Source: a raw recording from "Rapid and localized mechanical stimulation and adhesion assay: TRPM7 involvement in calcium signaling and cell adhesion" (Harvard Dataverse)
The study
The authors vibrate the soft gel beside cultured human umbilical vein endothelial cells (HUVECs) with a glass probe and image intracellular calcium. One series varies gel coating, to alter adhesion; another compares TRPM7 siRNA with non-targeting siRNA.

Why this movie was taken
It is one of many raw recordings, not chosen for what it shows, from the coating series. This is the fully coated control: 20 kPa polyacrylamide, crosslinker-activated and fibronectin-coated, no siRNA, 37 °C. Left: DIC. Right: same field, YPet/ECFP ratio of the Cameleon calcium sensor (higher = more calcium); log colour scale blue ≤1.5, cyan 2.0, green 2.7, yellow 3.7, red ≥5. Brightness follows sensor fluorescence; colour in dim areas is unreliable. 40x widefield; pixel size unrecorded (about 0.4 µm, inferred). 15 unevenly spaced frames at 0, 30, 60, 90, 120, 203, 208, 218, 228, 238, 248, 258, 268, 278, 308 s. The stimulus falls in the gap between frames 5 and 6 (120-203 s): per the paper, the probe was set on the gel 6 µm from the cell edge, vibrated briefly (about 207 Hz) and lifted. The vibration is not filmed; probe position is not logged. Fluorescence was smoothed and background-subtracted; no bleach or drift correction.

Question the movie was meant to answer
Does the calcium ratio change after the vibration and, if so, where, how much and for how long?

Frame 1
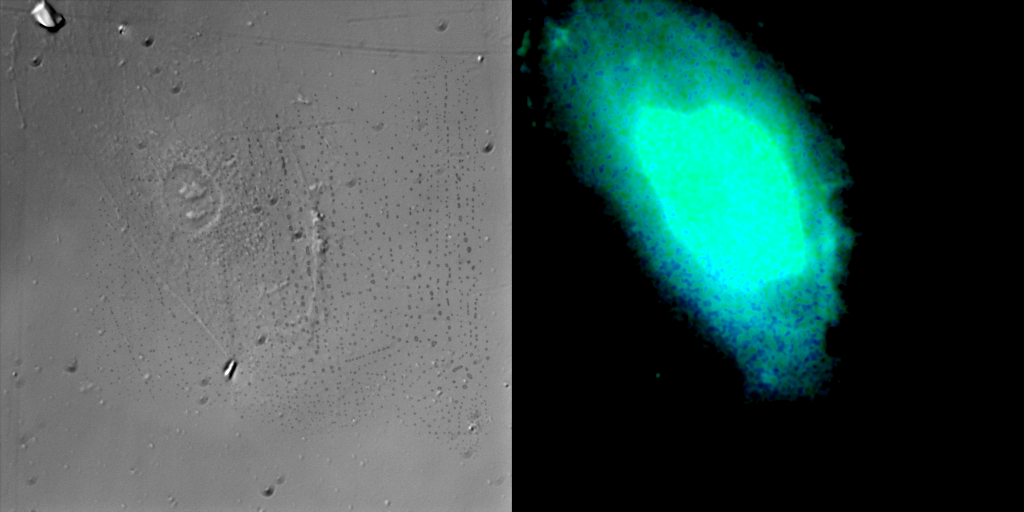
A single spread endothelial cell is at rest, holding its cytosolic calcium low and fairly even before any stimulus. Endothelial cells like this line blood vessels and convert mechanical force into calcium signals. Here the cell sits on fibronectin bound to a soft gel, which integrins normally grip and link to the actin cytoskeleton. Vibrating the gel beside the cell should therefore pull on it through its adhesions. In earlier work on these cells, such vibration drew calcium in through stretch-activated membrane channels, and release from the ER through IP3 signalling could spread the rise across the cell (PMC3203865); TRPM7 is a candidate channel in this study. Pumps (SERCA, PMCA) then return calcium to baseline.

Cameleon reports this because calcium-bound calmodulin folds onto its M13 peptide, raising FRET from ECFP to YPet. The ratio is near 2 to 2.3 across the nucleus and surrounding cytoplasm, with no local hot spot or wave. The brighter centre probably reflects more sensor in the thick cell body, not more calcium; speckle in the thin margins is unreliable.

DIC shows an intact oval nucleus with prominent nucleoli, granular perinuclear cytoplasm, a thin tapering lamella and an irregular ridge along one side, probably ruffled or partly retracted membrane. The rows of dark dots recur in the same places in recordings of other dishes, so they belong to the optics, not to the gel or to organelles.

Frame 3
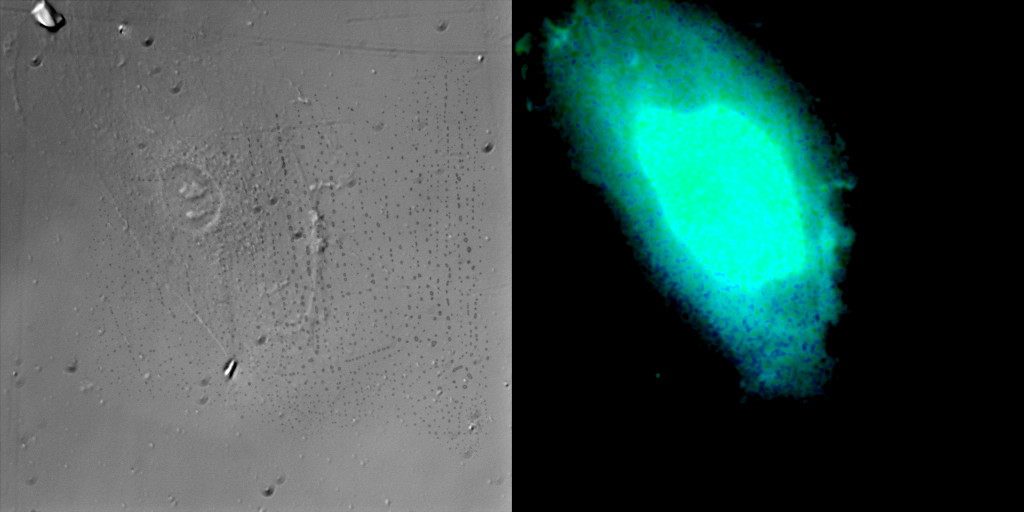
The cell is still holding its resting calcium level while it actively remodels one edge. By the background's acquisition times this is the 60 s frame, so the vibration has not yet happened. The Cameleon ratio stays near 2 to 2.3 across the nucleus and thick cytoplasm, with no spike or spreading wave. Small shifts in the thin margins are no larger than noise. Leak and pumping are therefore probably in balance, giving a steady baseline for judging any later rise.

The ridge lies along the cell's sensor-filled border and changes shape between frames. A short process now juts outward from its upper end, matched by a small sensor-containing projection, while the curved fold at its lower end stays almost unchanged. This supports ruffling membrane, probably driven by actin polymerization, over static retracted debris. The nucleus and cell body have not moved, so the cell appears firmly attached. Since no calcium rise accompanies the ruffling, edge movement alone later would not show a response to force.

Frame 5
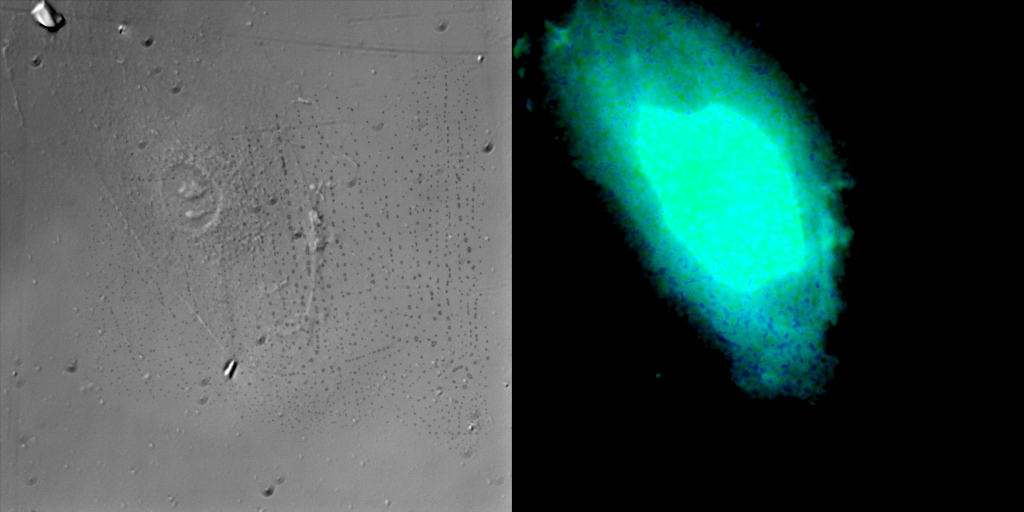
The cell reaches the end of its baseline with calcium still steady. By the background's times this is the 120 s frame, the last before the vibration. The Cameleon ratio stays near 2 to 2.3 over the nucleus and thick cytoplasm, without a spike, wave or clear upward drift, so pumping probably still matches leak. Two minutes without a spontaneous transient make it easier to attribute a later rise to the stimulus, although they cannot exclude a rare one.

The ruffling edge keeps turning over. The process jutting from the ridge's upper end is still there 30 s earlier but has now collapsed to small fragments and a faint arc, and its sensor-filled projection has dimmed. The cell has probably withdrawn it or folded it back as actin disassembled, though a shift out of focus could contribute. The nucleus and cell body stay in place, consistent with firm adhesion. The protrusion thus came and went without a detectable calcium change, at least at this 30 s sampling, which could miss brief flickers.

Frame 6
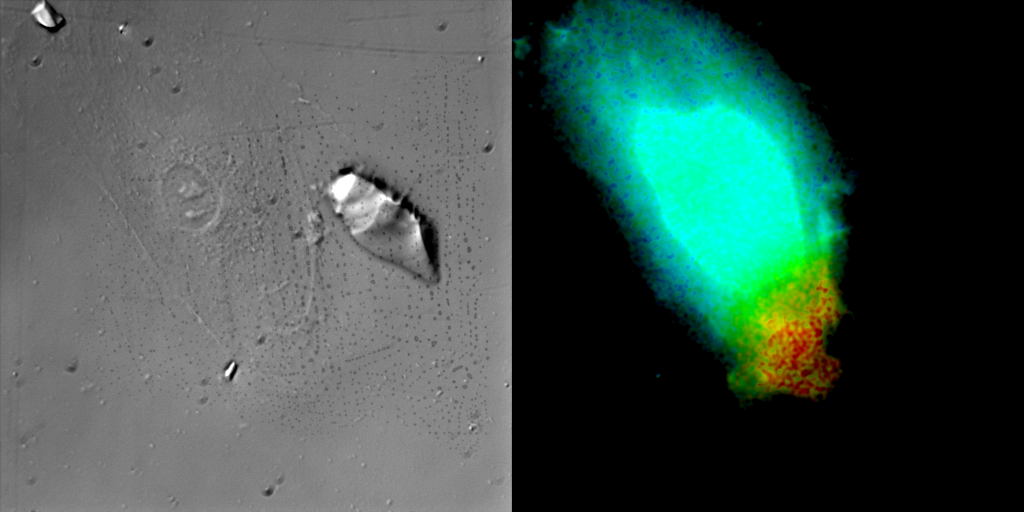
The cell has answered the stimulus with a strong, sharply localized calcium rise. This should be the 203 s frame, the first after the vibration. The Cameleon ratio at one tapered end has about doubled, from about 2 to a typical 4.1, reaching at least 5 in places, well beyond the earlier speckle in that dim margin. The peak lies on the side of the tip that continues the ruffled flank (about 4.3, against 3.4 on the opposite side). The rise falls steeply toward the cell body: the nearest rim of thick cytoplasm reaches only about 2.4, and the nucleus and opposite end stay near baseline.

This pattern suggests calcium entering locally, probably through force-opened channels, with buffers and pumps limiting its spread. In earlier vibration experiments on these cells a fifth of controls responded only locally, and blocking PLC or emptying the ER left mainly local responses (PMC3203865), so entry with little ER amplification would fit. An early IP3-receptor wave, or influx through a small membrane tear, would look similar here; the tip retains its sensor, so gross rupture is unlikely.

A large refractile structure now lies outside the ruffled border, possibly damaged gel or a loose fragment. It sits nearer the cell's flank than the calcium peak, so it does not pinpoint the stimulus. The nucleus and main cell body stay in place, so the cell has stayed attached, but the ruffled flank has lost part of its sensor-filled projections.

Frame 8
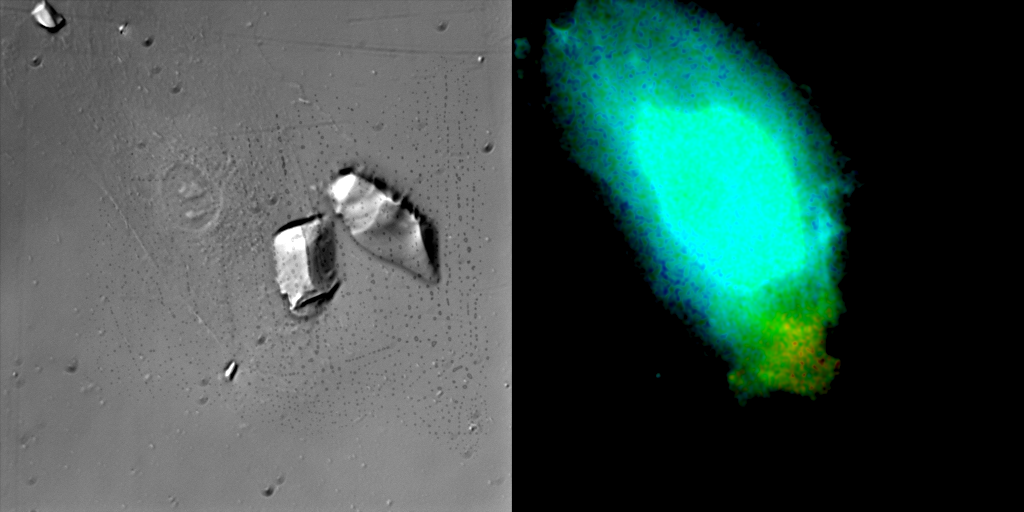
The cell first lets its calcium load spread across the tip, then begins clearing it. By the background's times this frame is 218 s, 15 s after the previous one. Over the first 5 s the peak holds at about 4.1 while the elevated zone slides away from the ruffled side: the upper part of that side drops from about 3.3 to 3.0, the opposite side of the tip rises from 3.4 to 3.6, and the adjoining thin margin climbs from about 2.35 to 2.7. Over the next 10 s the whole zone falls. The tip is now typically 3.1, about half its rise gone, and the area above 2.7 has more than halved, shrinking toward the tip.

A rise that moves sideways as its first side fades fits calcium diffusing from an entry site on the ruffled side where channels are already closing, with PMCA, SERCA and buffers then winning. Slower or later local release on the far side would look similar. The thick cytoplasm beside the tip reached only about 2.4 before returning to baseline, and the nucleus never rose, which argues against a regenerative IP3-receptor wave, though not against local ER release. A small membrane tear resealing could decay similarly.

A second faceted structure, first blurred and then sharp, now covers the ruffled flank and the edge of the hot zone. It is probably a fragment settling into focus, which makes probe damage a less secure reading of the first structure too. Its arrival provokes no fresh calcium rise. The flank's sensor-filled projections keep shrinking, as they had begun to do before it came to rest.

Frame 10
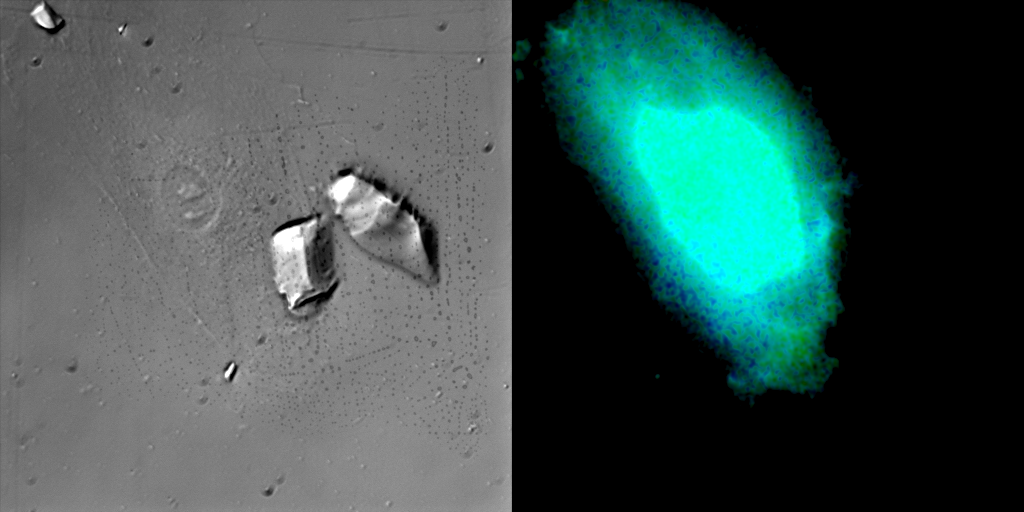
The cell has now cleared about nine tenths of the calcium signal from its stimulated tip. This frame is 238 s, 20 s after the last. The Cameleon ratio there falls from about 3.1 to 2.4 in the first 10 s, then to about 2.2, with the ruffled side of the tip highest at 2.3. The regions nearest the cell body and on the opposite side recover first, leaving a weak remnant where the ratio had peaked.

Removal by PMCA and SERCA, plus diffusion into the larger cell body, now probably outweighs any remaining entry. The signal above baseline shrinks by a little more than half every 10 s, as expected when removal scales with the remaining load, although the sensor's nonlinear response means the ratio does not give pump rates directly. The nucleus and cell body show no rise, so calcium leaving the tip is apparently extruded, sequestered or diluted.

Near-complete recovery makes a persistent membrane leak unlikely. A quickly resealed tear remains possible, since HUVECs can reseal laser wounds within 30 s (PMC10161044). The nucleus stays in place, so the cell has not detached, but the ruffled flank continues to draw in and its projections fade.

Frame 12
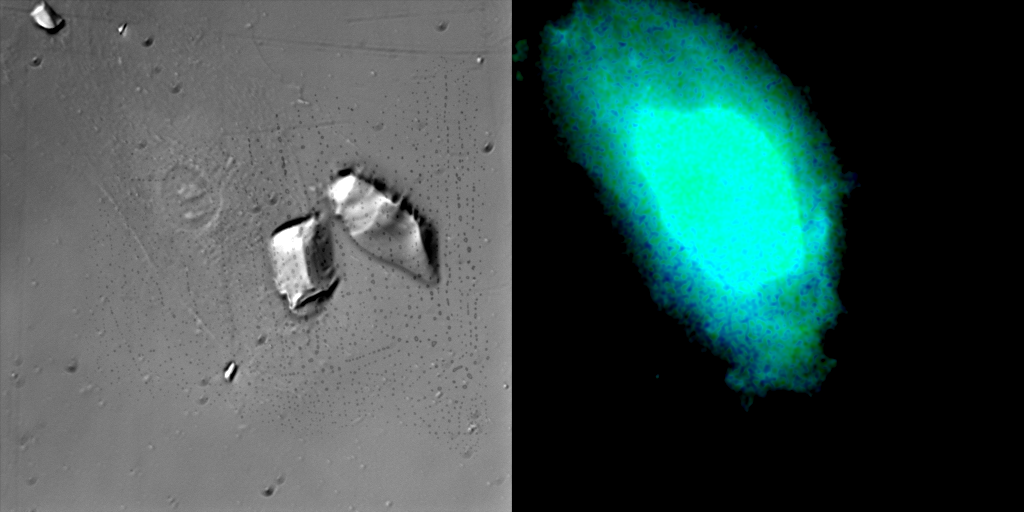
The cell has almost finished restoring resting calcium at the stimulated tip. By the background's times this frame is 258 s, 55 s after the first image following the vibration. Over these 20 s the tip's average Cameleon ratio eases from about 2.2 to 2.1, leaving roughly a twentieth of the rise. The continuous elevated patch breaks into sparse flecks. Only the ruffled side of the tip, where the ratio had peaked, still averages above its own resting value (about 2.15 against 2.0), a small excess in a dim area.

PMCA, SERCA and diffusion are probably removing the last excess, with little entry left to oppose them. The decline is gradual and shows no rebound, which argues against a second release or a large sustained store-operated entry, though a weak lingering entry at the ruffled side would not be excluded. The nucleus stays near 2.1, so the response has remained local throughout the imaged period, though a brief earlier wave could have been missed in the unfilmed gap.

The nucleus stays in place, consistent with an attached cell. The ruffled flank is now visibly smoother and has withdrawn its sensor-filled projections, probably by actin disassembly or contraction.

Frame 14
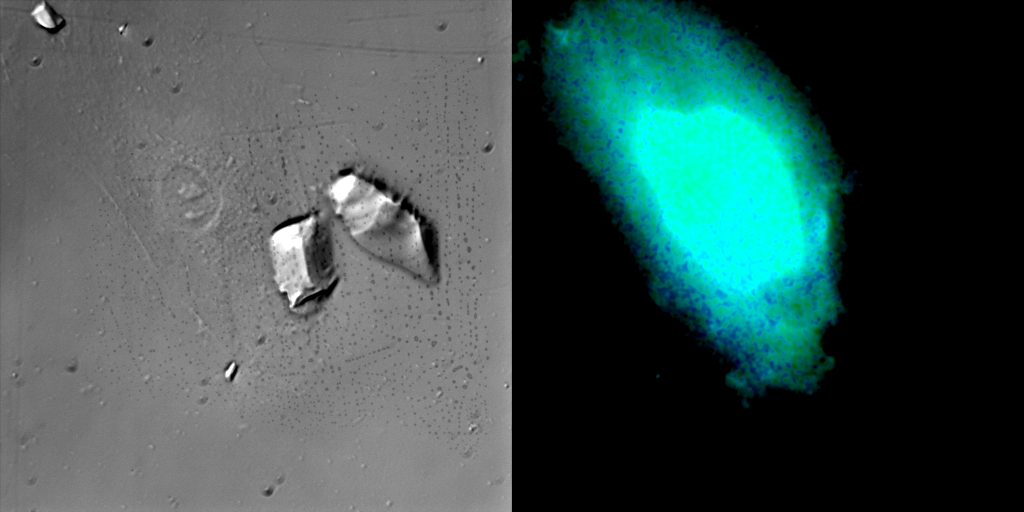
The cell is back near rest, holding calcium steady rather than still clearing much. By the background's times this is the 278 s frame, 75 s after the first post-stimulus image. Over these 20 s the Cameleon ratio over the nucleus and thick cytoplasm stays near 2.1. The stimulated tip keeps only scattered flecks, which shift between images without any renewed rise, and its ruffled side still averages slightly high, near 2.2.

Leak and pumping have therefore probably come close to balance. The dim flank near the tapered end shows more low-ratio speckle than in the previous frame, but no more than at the start of the recording, and the whole cell body reads only about 1-2% lower. That is no evidence that pumps have driven calcium below baseline.

The nucleus and two refractile structures stay close to where they were, and the cell remains attached beside them without further calcium entry. Continued contact with these structures alone is evidently not enough to sustain a detectable response. The ruffled flank stays smooth, with no new protrusion.

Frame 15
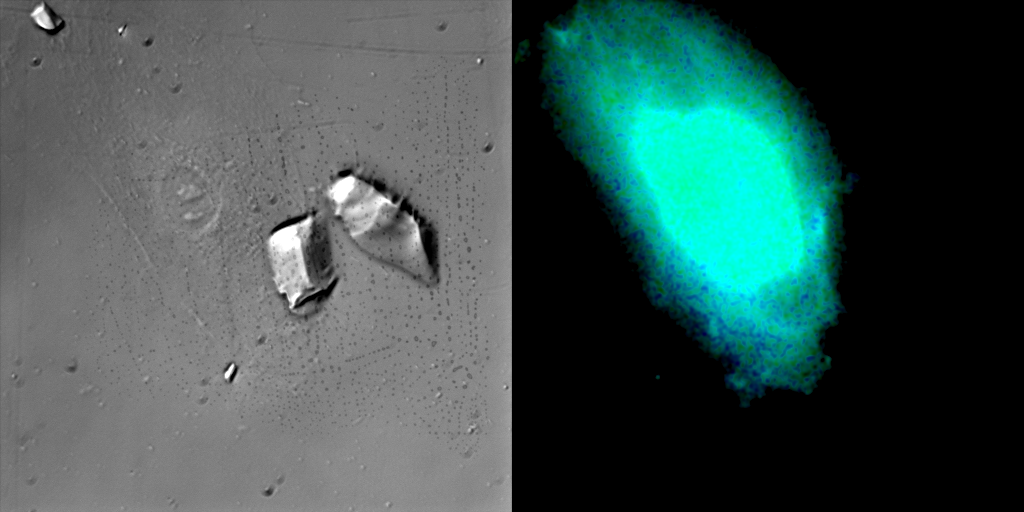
The cell holds its recovered resting calcium to the end of the recording, 105 s after the first post-stimulus image. Over the final 30 s the Cameleon ratio stays near 2.1 across the nucleus and thick cytoplasm, and the stimulated tip shows no renewed rise. Its ruffled side eases to about 2.1, leaving at most a faint excess over rest. Leak and pumping therefore probably remain balanced, with no sign of a delayed release or oscillation at this sampling.

The low-ratio speckle along the dim flank is slightly sparser and rearranged, as expected of noise. The nucleus persists and has moved only with the gel, by about 1 µm, so the cell remains attached. The ruffled flank has not recovered the sensor-filled projections it carried before the vibration; its edge now lies about 2 µm further in.

Overall, this cell answered with one local rise, from about 2 to at least 5, with half the rise lost by the third post-stimulus image (15 s after the first) and nearly all within 55 s. Force-gated entry remains likely but unproven; onset and true peak fell in the unfilmed gap, and this movie alone cannot identify TRPM7 or show that adhesion was required.

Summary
This endothelial cell keeps resting calcium low by balancing leak against pumps. In other work, force reaching the membrane through the matrix and adhesions opens calcium channels, and ER release can spread the rise through the cell (PMC3203865). PMCA and SERCA then remove the load.

Times here are acquisition times. From 0 to 120 s the Cameleon ratio stayed near 2 to 2.3, while a ruffling flank extended and withdrew a process. At 203 s, the first image after the vibration, one tapered end had reached a typical 4.1 and at least 5 in places, highest on its ruffled side, with a steep fall toward the cell body. By 208 s the zone had shifted across the tip while its peak held. The tip was typically 3.1 by 218 s, 2.4 by 228 s, 2.2 by 238 s and 2.1 by 258 s, with no rebound through 308 s. The nucleus showed no rise, and the nearest thick cytoplasm only a brief one, to about 2.4.

The cell stayed attached, but its ruffled flank lost its sensor-filled projections after the vibration and drew in by about 2 µm. Local channel entry followed by pumping and diffusion is the likeliest account. Local ER release or a quickly resealed membrane tear remain possible.

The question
Yes: calcium rose after the vibration, mainly in one tapered end, with about 15% of the cell's footprint above a ratio of 2.7. The ratio roughly doubled, from about 2 to 4.1, and reached at least 5 in places. Half the rise was gone at 218 s, about nine tenths at 238 s and nearly all at 258 s, 55 s after the first post-stimulus image. A faint excess may linger on the ruffled side of the tip.

The movie answers this partly. Frames 1-5 establish the baseline, frame 6 (203 s) shows the rise, frame 7 its sideways spread, frames 8-12 the decay, and frames 13-15 stable recovery. Where is fairly clear, although the tip is dim. True peak, onset and total duration are uncertain because the stimulus was unfilmed and the colour scale tops out at 5. Another cell on the same kind of gel showed a second local rise more than two minutes after its stimulus, away from its first, so timing alone does not prove cause. One cell cannot establish the cause or an effect of adhesion.

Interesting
1. Between 203 and 208 s the ruffled side of the hot zone began to fade while the opposite side and the thin margin beside it still rose; the zone then shrank back toward its original peak. Calcium may have entered on the ruffled side and diffused across the tip, or release may have followed later elsewhere. The shift is clear, its cause uncertain. Imaging through the stimulus, with external calcium removed or SERCA blocked in separate cells, could separate these.

2. The flank extended and withdrew a process between 30 and 120 s without a detectable calcium change. After the vibration it steadily lost its sensor-filled projections, already partly at 203 s, before the second refractile structure came to rest on it. Calcium-driven contraction, direct mechanical damage or ordinary ruffle turnover could each cause this. Rapid imaging with an actin marker, with and without BAPTA or a myosin inhibitor, would test it.

3. A second refractile structure settled over the ruffled flank between 208 and 218 s while tip calcium was falling, without provoking a local rise. It then slipped a further 1-2 µm relative to the gel, so it is probably a loose fragment. The flank may be less mechanosensitive, or contact too gentle. Confidence is low: the structure's identity and contact force are unknown. Calibrated bead or probe contacts at flank and tip, with membrane-impermeant dye to detect tears, would tell.

